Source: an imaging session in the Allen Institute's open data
# VIP cells lose most of their response to new pictures within half an hour, and running brings it back

When this mouse first saw an unfamiliar set of pictures, seven of the 16 VIP interneurons recorded in its primary visual cortex went from near silence to intense activity. Half an hour later the population's response in the resting animal had shrunk to about a quarter of its early size, although the mouse was telling the pictures apart better than before. Then the mouse gave up the task, but it still ran in short bouts. During those bouts the same pictures drove the cells about six times harder than at rest. The visual input was evidently still reaching them.

The other nine cells, which the pictures had barely moved at rest, showed a signal of their own after the mouse quit. As a group they rose whenever the screen stayed blank. Two patterns of VIP activity that are usually compared between sessions, a response to pictures and a ramp during blanks, thus appeared within a single hour, largely in different cells.

## The circuit and the experiment

VIP cells are inhibitory neurons named for the vasoactive intestinal peptide they make. Other work shows that they inhibit somatostatin cells, which inhibit pyramidal cells, so VIP activity can loosen the brake on the local network. Somatostatin cells inhibit VIP cells in return (eLife 2020, PMC7591255). Acetylcholine from the basal forebrain excites VIP cells through nicotinic receptors (Frontiers in Systems Neuroscience 2013, PMC3540901). In the task used here, new pictures are known to excite VIP cells. Familiar pictures suppress them, and their activity then ramps up during the blanks (eLife 2020, PMC7043888).

The cells lay 175 micrometres deep, in layer 2/3 of a five-month-old female mouse. They carried the calcium indicator GCaMP6f and were imaged 31 times a second. The mouse watched a picture flash for 250 ms every 750 ms and earned water by licking when the picture changed. Five changes in the first three minutes were rewarded for free. About 4% of flashes were omitted. The animal knew the task and had met omissions before, but had never seen these eight pictures. Five minutes of grey screen came before and after the hour of pictures, and a short film, repeated ten times, closed the session.

Activity is given as the percentage change in fluorescence (ΔF/F), which understates the true change because much of the measured brightness is a constant background. A flash response is the rise from picture onset to about 300 ms later, averaged over the 16 cells unless stated otherwise. Stray light from the screen confirmed that the stimulus and imaging clocks agreed to within one frame.

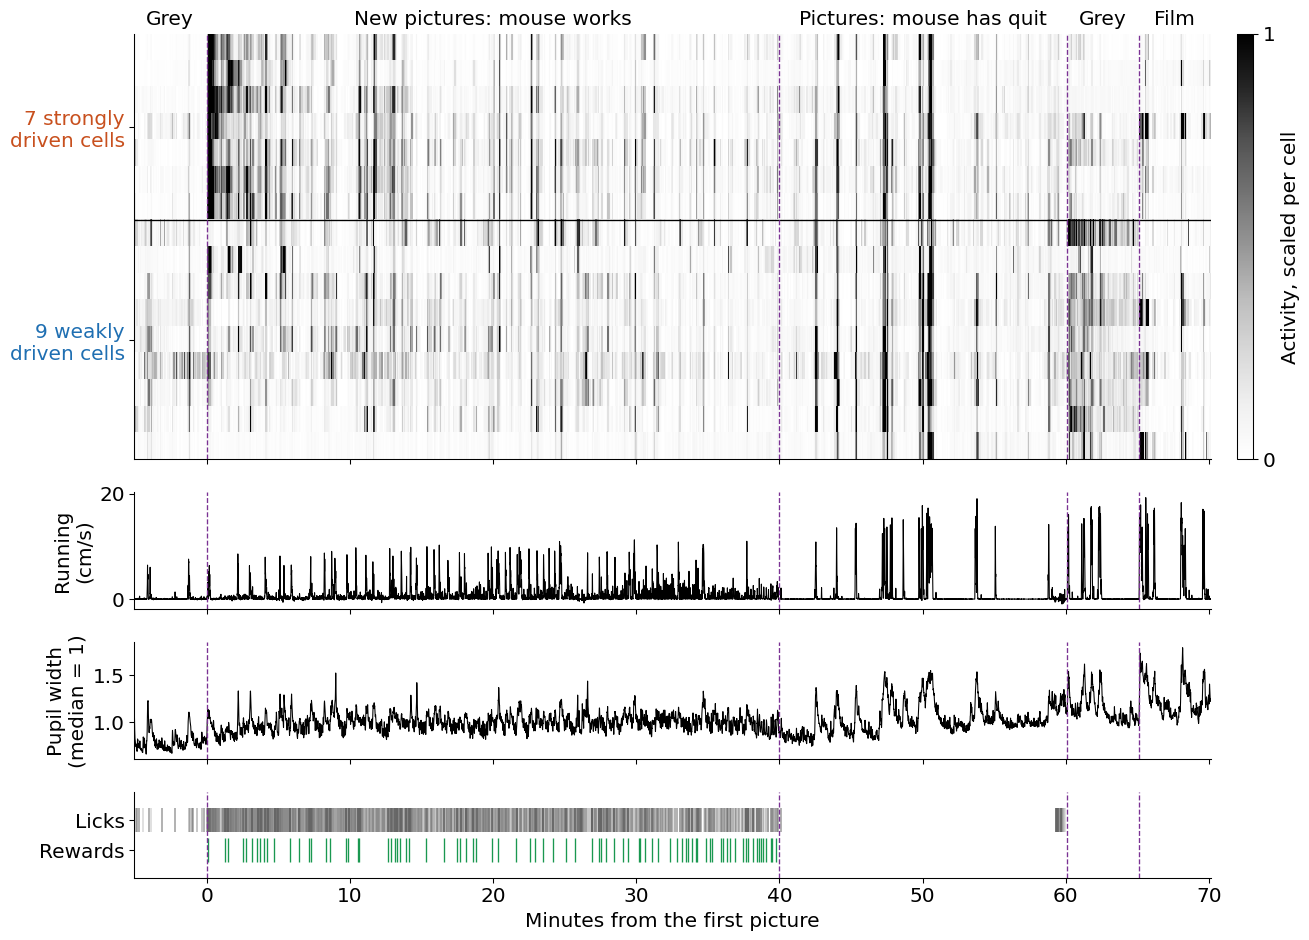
The figure shows the whole session, one row per cell, with darker shades for more activity. For 40 minutes the mouse worked, catching 79 of 100 changes. It also guessed freely, especially at first: once it had paused for three seconds, it licked at 31% of unchanged flashes. Then it quit and caught none of the last 117 changes. It ran for only 5% of the hour, in brief bouts that occurred throughout and became faster after it quit.

## 1. New pictures drive seven cells hard

All 16 cells followed the flashes more closely than chance allows, but very unequally. In the first ten minutes, with the mouse still, seven cells had flash responses of 7 to 24%, and nine had responses of 0.4 to 4%. I will call them the strongly and the weakly driven cells. The labels are a convenience and may mark two ends of a continuum.

In the strongly driven cells each response arrived before the last had decayed. Their sustained level at rest rose from 4% on the opening grey screen to 72% in the first minute of pictures, then sank to 25% in minutes 2 to 5. The weakly driven cells joined the first few seconds of the surge, but their resting level over the first minute stayed low, at 4% against 6% before.

The cells largely agreed about which pictures mattered. Over the hour, 11 of the 16 preferred the same one. The best picture evoked 8.2% across the population and the worst 1.4%. At rest, the ranking of the eight held from the first 20 minutes to the last (rank correlation 0.88), although the top two swapped places. Such agreement would arise if each VIP cell pooled input from many nearby pyramidal cells and so reported how strongly a picture drives this patch of cortex. That mechanism is an inference, since no pyramidal cells were recorded.

## 2. The response fades while the mouse is still working

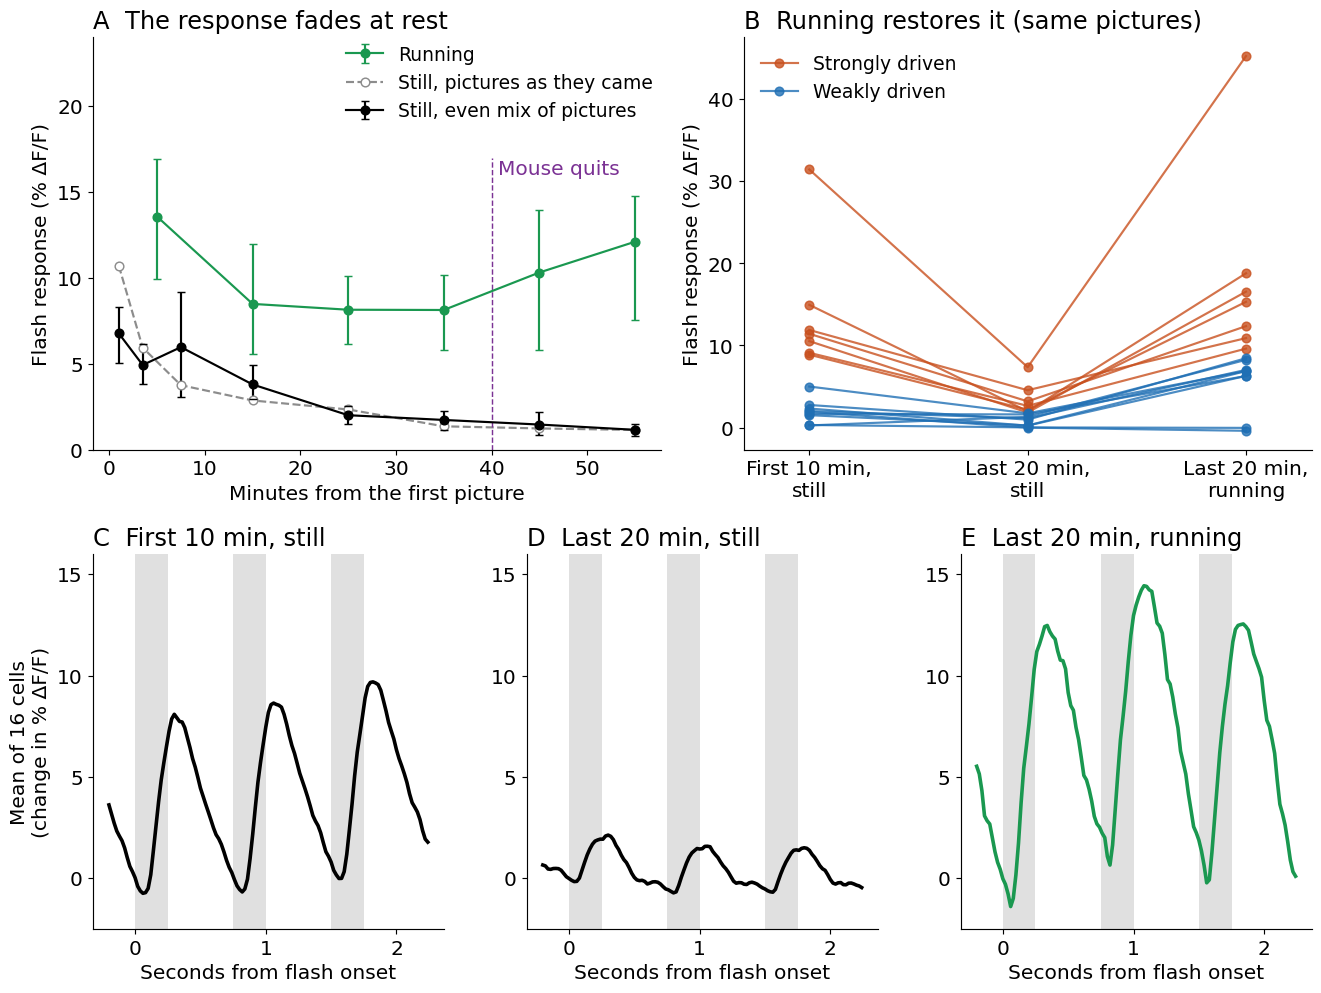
With the mouse still, the response to a repeated picture was 10.6% in the first two minutes and averaged 6.0% over the first ten. By minutes 30 to 40 it was 1.3%, and in the last 20 minutes it was 1.1% (panel A; error bars are 95% intervals). The steep start is partly an accident of order, because the two most effective pictures happened to come first. For an even mix of pictures, the response began near 7% and fell with a time constant of roughly 15 minutes (95% interval, 8 to 30). The response to every picture declined, and so did 14 of the 16 cells. The other two had barely responded to begin with.

Loss of interest in the task does not explain this. The fall was nearly complete before the mouse quit, and the hit rate was 82% in the first ten minutes and 79% in minutes 30 to 40. Guessing dropped from 53% to 15% between those periods, so the mouse was actually improving. It licked half as often, but responses well away from any lick also fell, from 3.4% to 1.0%. Pupil width at rest differed by only 3%. Bleaching and drift are unlikely causes, since the typical cell lost only 6% of its brightness above background.

Whether the cells were learning each picture or growing used to the situation as a whole remains open. Most pictures drove the cells more on their first run of flashes than on their second, which hints that each picture has its own novelty. The last to be introduced, seven minutes in, evoked 28% on its very first flash, but the mouse was running at that moment. Elapsed time and the number of exposures to a picture predicted responses about equally well.

One candidate mechanism is growing inhibition. Somatostatin cells in layer 4 become more active as a stimulus grows familiar over days (Journal of Neuroscience 2021, PMC8287992), and a faster version of that change in layer 2/3 would suppress VIP cells. A waning neuromodulatory response to the new situation could do the same.

## 3. Running restores the faded response

In the last 20 minutes, flashes that arrived while the mouse ran evoked 11.3%. A third of them happened to show the best picture, and the same mix of pictures evoked 1.9% at rest, so running raised the response about sixfold. That took it above the 7.2% these pictures had evoked at rest in the first ten minutes (panels B to E all use this mix; grey bands mark flashes). The estimate rests on 84 flashes in nine episodes of running, and each episode showed the effect, with means from 5 to 16%. Fourteen of the 16 cells gained. Those that had responded most when the pictures were new responded most again (rank correlation 0.82).

The restored response was visual. It rose and fell with each flash, on top of a large sustained elevation, and it was absent for nearly all flashes omitted during running. Five of the strongly driven cells depended heavily on the combination of pictures and running. When the mouse ran in front of the grey screen, they reached only 10 to 22% of the level they reached when it ran in front of pictures, whereas the other two reached about half or more. Only four grey-screen bouts were available for that comparison.

Arousal probably contributes as well as locomotion. The pupil was nearly 40% wider during the late bouts. Even in the still mouse, late responses were 2.7% when the pupil was wide and 0.8% when it was narrow. Running also boosted responses before they had faded, so the rescue may be incomplete: the few flashes seen while running in the first ten minutes evoked 14%, and those in the middle of the session about 8%.

A simple account is that both novelty and arousal hold these cells near firing threshold. As novelty wears off, the same visual input stops producing many spikes until running depolarises the cells again. Acetylcholine is a likely agent, because cholinergic axons in visual cortex signal locomotion (eLife 2024, PMC11281783). The indicator itself responds more steeply when calcium is already raised, so the sixfold gain in fluorescence may overstate the gain in spikes.

## 4. A response to omissions appears after the mouse quits, in the other cells

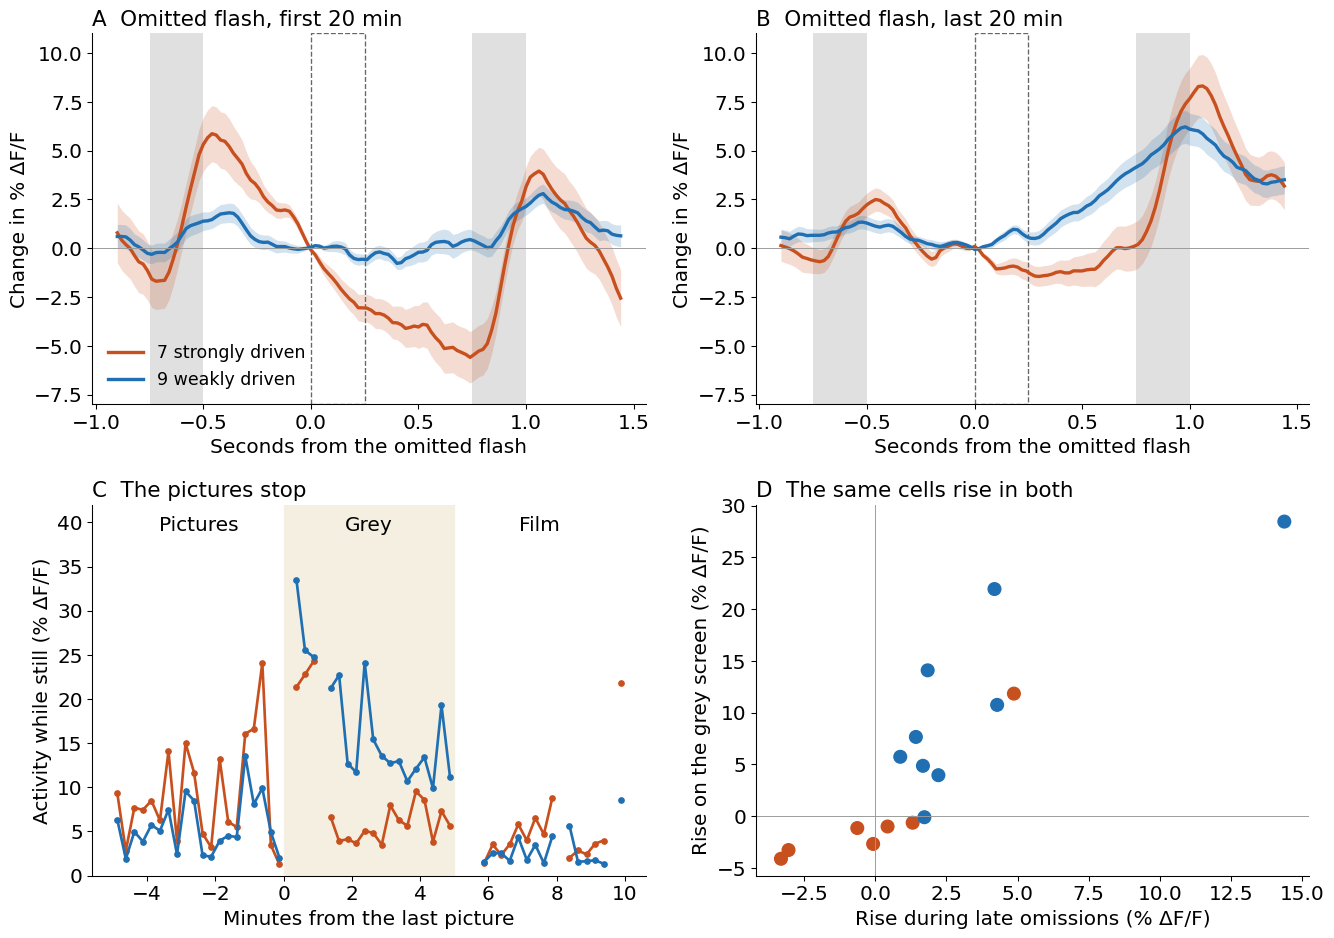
Early in the session an omitted flash evoked almost nothing (panel A; the dashed box marks the missing picture). The strongly driven cells simply decayed, and the weakly driven cells stayed flat. In the last 20 minutes the weakly driven cells climbed steadily through the gap (panel B). With the mouse still, their rise before the next picture averaged 0.4% over the 40 minutes of work, indistinguishable from zero, and 3.6% afterwards. It reached full size within ten minutes of quitting and grew no further. Four cells ramped reliably on their own by the end, whereas none had at the start. The largest ramp grew from 2% to 14% and supplied about two-fifths of the group's rise. The strongly driven cells, as a group, did not ramp, and the pupil did not widen during the gap.

The flash that followed an omission largely escaped the fade. In the first ten minutes it evoked 5.5%, much like the 6.0% of an ordinary repeat. In the last 20 minutes it still evoked 4.3%, while repeats had fallen to 1.1%. The longer gap may give adapted inputs time to recover. At rest, the late circuit responded mainly to breaks in the sequence.

Ramping is the published signature of familiar pictures, so the population may have begun that transition on the first day. If so, it had not finished, because the pictures still excited the cells on average. But the ramp became clear only once the mouse quit, so disengagement explains it at least as well as familiarity.

## 5. The ramping cells stay active for minutes on a blank screen

A ramp during an omission could be a prediction that a picture is due. The end of the task suggests something simpler. When the pictures stopped for good, the resting activity of the weakly driven cells tripled, from 5% to 16% (panel C). It was still 13% in the last two minutes of grey, when the pupil had returned to its earlier size and no flash had appeared for three minutes. During the film it dropped to 3%. The strongly driven cells rose briefly but averaged 9% both before and after the pictures ended.

The size of a cell's omission ramp closely predicted its rise on the grey screen (panel D; rank correlation 0.89 across all 16 cells, though less certain within the nine alone). One strongly driven cell did both, so the division is not absolute.

My reading is that patterned stimuli hold these cells down, and that the omission ramp is the first second of their release. This fits the known suppression of VIP cells by high contrast (PMC7591255), and it needs no knowledge of when the next picture is due. The release seems to need arousal too. On the grey screen before the task the same cells sat at only 6%, but the pupil was then 28% narrower. In the 13 seconds of that period when it was of middling width they reached 11%, close to their 13% at that width on the closing grey screen. Their preference for a blank screen may therefore have been there from the start.

Without any stimulus, the cells also waxed and waned together. The average correlation between pairs was 0.38 on the grey screen and 0.58 during the task. On the grey screen, population activity tracked the pupil with a correlation of about 0.7 and led it by about 0.7 seconds. Pairs that were closely coupled on the grey screen tended to be coupled during the task (correlation 0.49 between the two patterns). That resemblance fell to 0.15, no better than chance, when only still periods were compared. What spontaneous and evoked activity have in common here is probably a shared input that accompanies movement and arousal.

## 6. The cells respond late and in a stable order

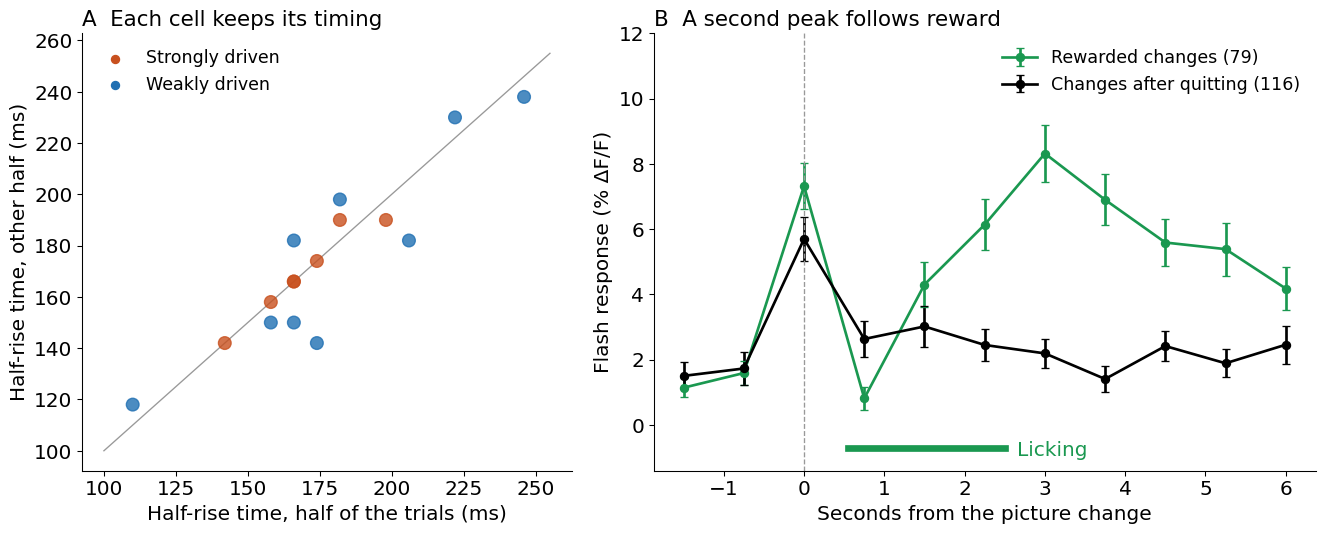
The typical cell reached half of its flash response about 165 ms after picture onset and peaked near 300 ms, after the picture had gone. Half-rise times ranged from about 120 to 240 ms. The strongly driven cells clustered between 140 and 200 ms, and the weakly driven cells supplied both extremes. The order repeated across independent halves of the trials (panel A; rank correlation 0.85). It also held between the first quarter of the hour and the rest (0.89), even as the responses shrank.

Fading therefore turned the response down without rearranging it. The slow rise suits excitation relayed through the cortex, and it suggests that any disinhibition would act mainly on the later part of the pyramidal response. These times include the lag of the indicator. Cells may differ in how they handle calcium, so the order is not evidence that one VIP cell drives the next.

## 7. Changes excite the cells whether or not the mouse acts

Over seconds, the cells adapted to repetition. A changed picture evoked 7.0%, against 1.9% for the flash just before it, and all 16 cells showed the increase. This is what would be expected if a new picture recruits excitatory inputs that have not yet adapted.

The change response did not predict the decision. It was 7.3% on hits and 9.5% on the 21 misses made while the mouse was working, with no reliable difference. In the still mouse it was 3.7% in the ten minutes before quitting and 4.0% afterwards. High VIP activity beforehand, if anything, went with failure. The median level before misses was twice that before hits, 11.7% against 5.6%. The pupil was also wider and the wheel more often moving before misses, so this probably reflects a restless animal.

After a rewarded change, the cells went through a second cycle (panel B; error bars are standard errors). The next flash, which arrived as the mouse drank, evoked only 0.8%. Responses then swelled to 8.3% three seconds after the change, just as licking ended. That was as large as the change response itself, although the picture was by then on its fifth showing. The swell occurred in all 16 cells and remained when the wheel was still. It was missing after the mouse quit.

Reward is known to recruit VIP cells across the cortex (eLife 2022, PMC9683790). Here the effect came late and took the form of larger visual responses, alongside a widening pupil. Responses were also fairly high three seconds after misses, at 6.2%, so I favour a wave of arousal in the working animal over a specific reward signal. The initial dip is less secure, because the brain moves during licking.

## What this suggests about the circuit

In this one mouse, the VIP response to a picture depended on how long the new pictures had been showing and how aroused the animal was, and running could make up for the fade. Lost novelty is the likeliest cause of that fade, but no session with familiar pictures was available for comparison. If these cells disinhibit their neighbours as they do elsewhere, this patch of cortex had its brake loosened on nearly every flash for the first few minutes. Later that happened mainly at changes, after gaps, after rewards and during running. Performance improved as the response fell, so the large early response was evidently not needed to detect changes. A role in learning the new pictures is plausible but untested.

The split between picture-driven and blank-preferring cells may reflect molecular subtypes, which are known to differ in how they follow brain state (Nature 2022, PMC9279161). It could also reflect where each cell's receptive field fell on these eight pictures. Following the same cells through later sessions would show whether the early responders eventually learn to ramp, or whether familiarity hands the activity from one set of VIP cells to another.

